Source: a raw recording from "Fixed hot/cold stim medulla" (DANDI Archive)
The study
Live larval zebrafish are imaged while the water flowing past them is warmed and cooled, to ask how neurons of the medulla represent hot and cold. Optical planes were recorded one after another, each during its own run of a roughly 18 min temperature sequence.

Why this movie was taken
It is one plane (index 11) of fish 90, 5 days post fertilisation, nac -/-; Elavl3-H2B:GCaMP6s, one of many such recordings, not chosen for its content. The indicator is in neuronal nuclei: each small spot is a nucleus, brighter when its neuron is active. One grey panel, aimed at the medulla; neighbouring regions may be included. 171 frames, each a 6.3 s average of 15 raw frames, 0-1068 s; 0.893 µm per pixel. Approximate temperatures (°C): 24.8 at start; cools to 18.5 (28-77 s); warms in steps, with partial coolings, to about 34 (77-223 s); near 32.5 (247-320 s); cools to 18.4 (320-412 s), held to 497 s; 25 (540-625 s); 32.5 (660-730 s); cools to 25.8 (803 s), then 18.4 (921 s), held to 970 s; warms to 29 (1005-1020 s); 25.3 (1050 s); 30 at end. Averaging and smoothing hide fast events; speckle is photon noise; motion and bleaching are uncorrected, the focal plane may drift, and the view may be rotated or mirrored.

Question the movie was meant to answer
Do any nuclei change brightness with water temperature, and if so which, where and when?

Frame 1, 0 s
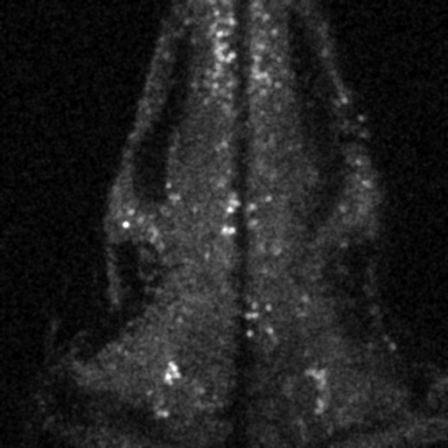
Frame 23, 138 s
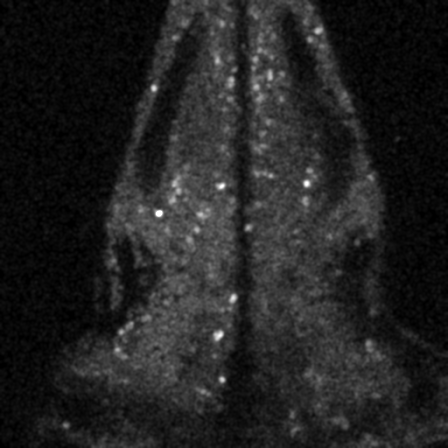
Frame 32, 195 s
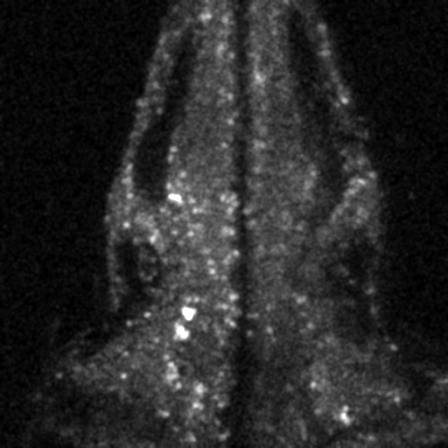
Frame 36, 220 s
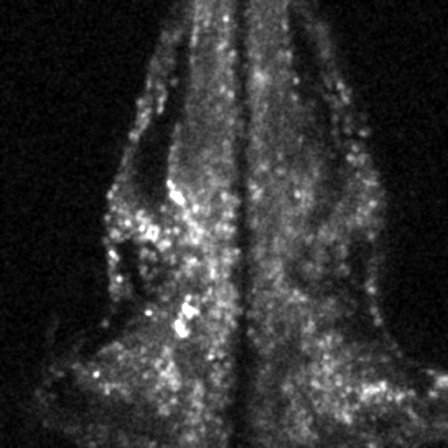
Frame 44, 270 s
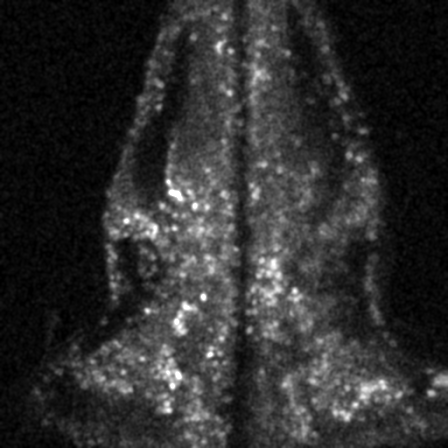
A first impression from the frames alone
At about 25 °C the active ensemble seems to depend on thermal history: one set before cold, a different set after it. The water is near 25 °C at 0 s, 823-854 s and 547-635 s, yet the active nuclei differ. Before cold (0-25 s, 823-854 s) the paired broad-end clusters are lit and the lateral nuclei beside the neuropil are weak or absent. After cold (547-635 s) those clusters are dark in the favoured half, while lateral nuclei, including the isolated one, are bright. This could mean these neurons report direction of change or recent history (adaptation, rebound) rather than absolute temperature. The notes treat the cluster and the lateral nucleus as separate puzzles, not as two complementary sides of one hysteresis. The strong alternative is that the optical section lags temperature by about a minute, which would create exactly this hysteresis by exchanging nuclei.

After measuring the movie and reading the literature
Focus drift mimics thermal memory in fish hindbrain
Different neurons are bright at 25 °C before and after a cold spell in this fish, but most of that switch is explained by the imaged slice moving through the tissue as the water changes temperature; a brief flash of two lateral cells on re-warming may be a real response.

At about 25 °C this larva's hindbrain looks different before and after cold: 91 of 370 nuclei change, against about 6 expected from splitting one window. The proposed thermal memory mostly fails a depth check. No calcium-independent label or z-stack exists, so depth is relative.

Parts of the observation were wrong. The right cluster is bright after cold too. The lateral nuclei are not one class: a pair flashes and fades by 591 s, while the isolated nucleus stays bright.

The optical section moves with the stimulus. Dim structure, with bright nuclei clipped, shifts toward plane 14 when warm and toward plane 10 after cold, trailing temperature by tens of seconds. The strongest test compares the main plane after cold with plane 10 before cold at matched structure. Of 71 nuclei that differ before and after in the main movie, 11 still differ. Opposite-history differences (29 of 370) are about as many as same-history differences (25 of 370), and the pattern correlation is 0.819 against 0.837, where the unmatched main movie gives 0.252. The isolated nucleus became bright within 19 s at a constant 24.8 °C before any cold as the section moved. In plane 10 the left cluster dims over the same half minute before cold.

Evidence the other way: in the main movie's own best-matched frames, 41 of 91 differences persist, with correlation 0.583; that match is poorer (0.949) than within-state (0.984). The left cluster keeps a history term in regression, where depth and history are collinear (-0.85). A small left-cluster effect is not excluded.

The surviving candidate is the lateral pair, which flashes on two of three rewarmings and fades with temperature and local structure steady. Similar nuclei appear in planes 10 and 14, not 16. Against it, there is no flash at the first rewarming itself, one plane-10 nucleus brightens before warming begins, and plane 10 shows a bump before cold. Fish 85 cells partly respond to cooling. It is a few nuclei in one fish, not a population claim.

Processing: 6.3 s averaging and 1.3 px smoothing cannot create the switch, which lasts a minute or more, but they hide fast events. The uncorrected single-plane recording can create it, and I conclude it largely did (0.85). That the drift is thermal in origin is inference.

The record reports no result and searches found no source paper. Axial-shift artefacts are known (PMC7318612), as are transient temperature responses in flies (PMC10624821). The use is a warning: fixed regions of interest here can create false thermal hysteresis.

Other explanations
A. Stable history code (two complementary ensembles): 0.07. For: 41 of 91 differences persist at the imperfect within-movie match. Against: 11 of 71 cross-plane; isolated nucleus bright at 25 °C before cold; right cluster lit on both sides; left cluster dim before cold in plane 10.

B. Brief warming response of 2 lateral nuclei, on top of drift: 0.5. For: flash at 540-553 s and again near 1005 s with local structure steady (0.98 at 553-591 s); 2 of 350 nuclei meet the rule against 0.07 expected, also 1 of 346 (plane 10) and 2 of 227 (plane 14). Against: only 2 of 3 rewarmings from cold; no flash at 77-107 s, and a smaller one at 126-132 s while water cooled slightly. One of the plane-10 pair is already bright before warming (about 490 s). Plane 10 also has a bump at 31 s before cold. None of 195 nuclei in plane 16. Plane 14 drifts during its flash. Fish 85 cells partly respond to cooling and its section is unstable.

C. Right cluster tuned to about 25 °C regardless of direction: 0.25. For: on after warming to 25 °C and on cooling from 29 to 26 °C at a near-constant proxy. Against: dark at 101-126 s at 24-25 °C; in plane 10 bright at 18.7 °C.

D. Bleaching, saturation, lateral motion: <0.03.

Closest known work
PMC7318612 (opened, abstract and key points): axial shifts in two-photon imaging alter apparent activity-behaviour correlations; correction uses a reference volume. Same: z-shift read as activity. Differs: mouse synapses and running; here zebrafish nuclei, with drift following the temperature stimulus. The artefact kind is therefore known.

PMC10624821 (opened, passages): fly second-order thermosensory neurons give ON transients that track rate of temperature change. Same: transient response to changing temperature. Differs: fly; heating or cooling alike, lateral-horn targets only for fast changes (>0.2 °C/s). What would be left as new is a slow-warming transient in lateral zebrafish hindbrain, seen in few nuclei.

PMC6078815, an id tried from memory, was unavailable and is not evidence.

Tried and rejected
- Depth matching within the main movie: inconclusive; the best match remains poorer (0.949) than within-state (0.984), and 41 of 91 differences persist.
- Regression on depth plus history: settles the isolated nucleus; cannot separate the terms for the left cluster.
- Lagged and leaky temperature models of depth: r at most 0.75.
- Whole-field nuclear similarity includes static texture and could favour drift, so it was repeated on the 120 most variable nuclei; same result.
- Plane 16 for flashes: none.
- Fish 85 as a clean replicate: rejected (unstable section, some cooling responses).
- Depth in micrometres: impossible, plane spacing not in the record.

